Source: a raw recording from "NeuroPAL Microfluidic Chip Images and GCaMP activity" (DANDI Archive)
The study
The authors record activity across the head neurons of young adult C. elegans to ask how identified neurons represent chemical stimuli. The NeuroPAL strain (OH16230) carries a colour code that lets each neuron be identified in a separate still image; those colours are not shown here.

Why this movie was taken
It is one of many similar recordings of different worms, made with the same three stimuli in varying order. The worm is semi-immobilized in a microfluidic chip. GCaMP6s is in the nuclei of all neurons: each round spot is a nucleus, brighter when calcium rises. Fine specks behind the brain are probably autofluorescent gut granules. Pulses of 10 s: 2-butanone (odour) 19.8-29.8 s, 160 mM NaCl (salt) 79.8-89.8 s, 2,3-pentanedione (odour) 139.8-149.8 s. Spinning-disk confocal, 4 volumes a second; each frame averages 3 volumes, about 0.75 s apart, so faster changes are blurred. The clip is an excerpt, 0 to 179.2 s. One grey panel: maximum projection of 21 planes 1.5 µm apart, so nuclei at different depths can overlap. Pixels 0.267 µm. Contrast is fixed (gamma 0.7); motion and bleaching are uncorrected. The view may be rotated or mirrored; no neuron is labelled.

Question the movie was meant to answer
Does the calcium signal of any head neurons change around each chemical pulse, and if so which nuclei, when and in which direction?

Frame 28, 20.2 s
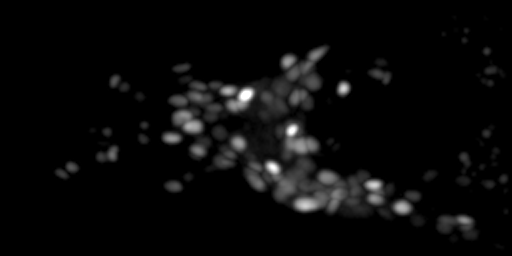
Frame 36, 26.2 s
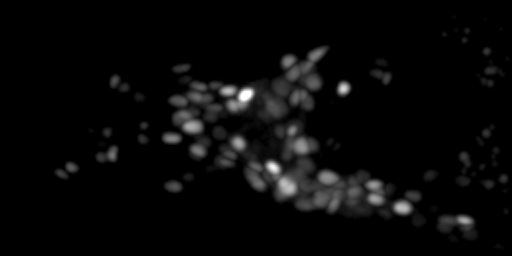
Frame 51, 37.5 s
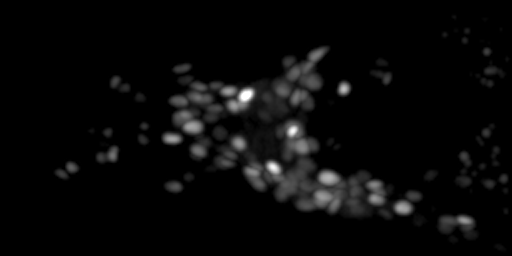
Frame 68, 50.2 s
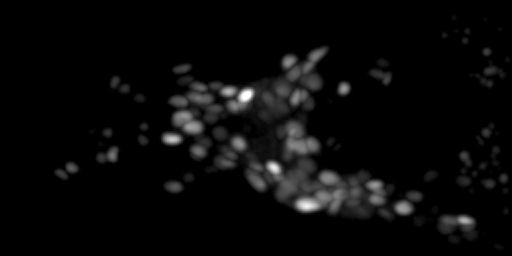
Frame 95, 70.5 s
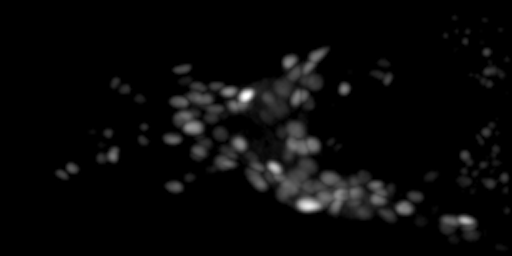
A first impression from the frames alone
Lateral-nucleus episodes come in two kinds: those that start with no stimulus near recruit a rear ventral partner, those that start at a stimulus edge do not. Frames: the compact lateral nucleus has five active episodes. In the three that begin away from any stimulus (from about 10, 124 and 171 s), the rear ventral nucleus also brightens, strongly in the last two (132.7-143.2 s and 179.2 s), and the small far-dorsal nucleus joins. In the two that begin just after a stimulus edge (about 31.5 s after butanone removal, about 82 s after salt onset), the lateral nucleus becomes just as prominent but the rear ventral one stays near its resting level (37.5-45.7 s, 85.5-96.7 s). During pentanedione the group also splits: the rear ventral nucleus is dim by 148.5 s while the lateral one is still bright. Inference: one neuron may be driven by two routes, an internal motor-like ensemble and a sensory route that leaves the ensemble out. The notes treat all five episodes as one rhythm.

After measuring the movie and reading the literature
Partner nuclei join every episode, sometimes late
In one worm, two nuclei said to stay near rest when a command-like nucleus switches on just after a stimulus edge in fact brighten in all five of its active spells, although in the two edge spells they are weaker and start 6 to 12 seconds after it; why they are late is not known.

What would decide the matter was not possible here: the nuclei cannot be named, the rhythm explanation was not tested in another worm, and in this worm it came out mixed.

The first reader saw a compact lateral nucleus (LAT) become active five times and proposed that self-started episodes recruit a rear ventral (RV) and a far dorsal (DOR) partner while stimulus-edge episodes leave RV out. The episodes are real, and two start about 2 s after an edge. But both partners rise in 5 of 5 episodes: RV by 115, 63, 102, 221 and 242%, DOR by 213-645%, at least 11 times frame noise. In the salt episode RV peaks at 102 s, after the reader's window. So 'stays near rest' fails.

Something of the idea survives. In both edge episodes, and in none of the other three, RV and DOR are smallest relative to LAT and latest (RV 6.0 and 8.25 s, DOR 6.0 and 12.0 s, against 0.75-5.25 s). With two against three, the best chance level is 1/10. A third nucleus is also later but not weaker. Other worms do not carry it: omissions were 4 of 92 nucleus-episodes at edges and 21 of 108 elsewhere; partners were weaker at edges in 5 of 23 nuclei, and later in 9 of 10, 1 of 8 and 1 of 5.

One possible cause of the delays is a separate rhythm of about 26 s (nucleus A). DOR starts within 1 s of its upswing in 4 of 5 episodes and RV within 1.5 s in 3 of 5; no time shift of 224 fits as well. Against it: A was picked after looking; RV precedes it by 3.8 s once and peaks again as it falls; DOR starts slightly before LAT once; product models and a two-state test fail; the best in-sample RV model uses the self-started flag. Phase and class are confounded.

The projection could mix depths, 0.75 s averaging blurs onset order within about a frame or two, display clipping may cut LAT peaks, bleaching inflates late relative rises, and the excerpt cuts off the fifth episode. None would create 11-fold-noise rises in separate nuclei, but they can distort ratios and sub-second order.

Neither source paper was readable. Nearest is PMC7014571: slow antagonistic head-motor rhythms nested in command states of immobilised worms. What is left as new is a variable follower delay in one worm. The firm result is a correction.

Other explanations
1. Two routes, the sensory one leaving the partners out (first reader). Against: both partners rise in 2 of 2 edge episodes; edge omissions are fewer, not more, in other worms (4 of 92 v 21 of 108). Likely 0.05.
2. Weaker form: sensory-started episodes recruit partners later and less. For: full separation of lag and relative size in this worm; best RV model uses the flag; later at edges in 9 of 10 nuclei in other2. Against: 2 v 3 episodes; later in only 1 of 8 and 1 of 5 in other3 and other4; weaker in only 5 of 23 nuclei over the three worms. Likely 0.3.
3. Chance with five episodes plus a trend in time. For: 1/10 at best; sizes are largest in the last two episodes, where bleaching inflates them. Against: several measures agree, although not independently. Likely 0.35.
4. A, RV and DOR are all followers of LAT with variable delay. For: A rises after LAT in four episodes. Against: A also rises at 64.5 and 153.8 s with LAT off and at 118.5 s before LAT. Likely 0.15.
5. Pure artefact (projection overlap, drift, clipping). Against: rises of 11-28 times noise in nuclei far apart. As whole cause 0.03; it may distort ratios. Rivals overlap and do not sum to 1.

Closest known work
Nearest: PMC7014571 (opened, passages only). Immobilised worms; antagonistic SMDD/RMED and SMDV/RMEV/VB01 oscillators, about 10-fold slower than in moving animals, nested in forward/reverse command states. Same: slow antiphase rhythm in immobilised animals alongside a command state, as A and its mate. Differs: mostly forward-state rhythms; passages read do not describe late followers in command episodes.
PMC13246447 (opened, passages): freely moving; head-steering neurons change with reversal state, SAA oscillations scale up throughout reversals. Differs: moving animals, named cells.
PMC13661047 (opened, passages): chip-held worms, bacterial pulses, AVA/RME/SMDD/SMDV clusters; motor and command clusters respond tens of seconds after stimulus change. Differs: no self-started v edge-started comparison in passages read.
PMC5780044 (opened, passages): AVA gates A-class motor-neuron oscillation by state. Differs: ablation and nerve-cord work.
Left as new: only the unnamed nuclei's variable delay in one worm and its possible link to rhythm phase, which is untested elsewhere.

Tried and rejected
Needed and not possible here: naming the nuclei (needs the NeuroPAL still), unprojected volumes, and follower delay against rhythm phase over many episodes in many worms. Done and against the rhythm gate: product models and cross-validation (CV-R2 -0.30 for RV and -0.17 for DOR with LATxA), two-state drift test (it ignores phase lag). All dynamic models cross-validate poorly (best 0.07). First scoring of other worms used a half-height threshold that mislabelled slow-onset episodes; redone in a check. Antiphase-pair search in other worms gave mainly background spots or baseline trends, so no repeat of the rhythm was shown. A parallel registration run returned no output; redone in checks.

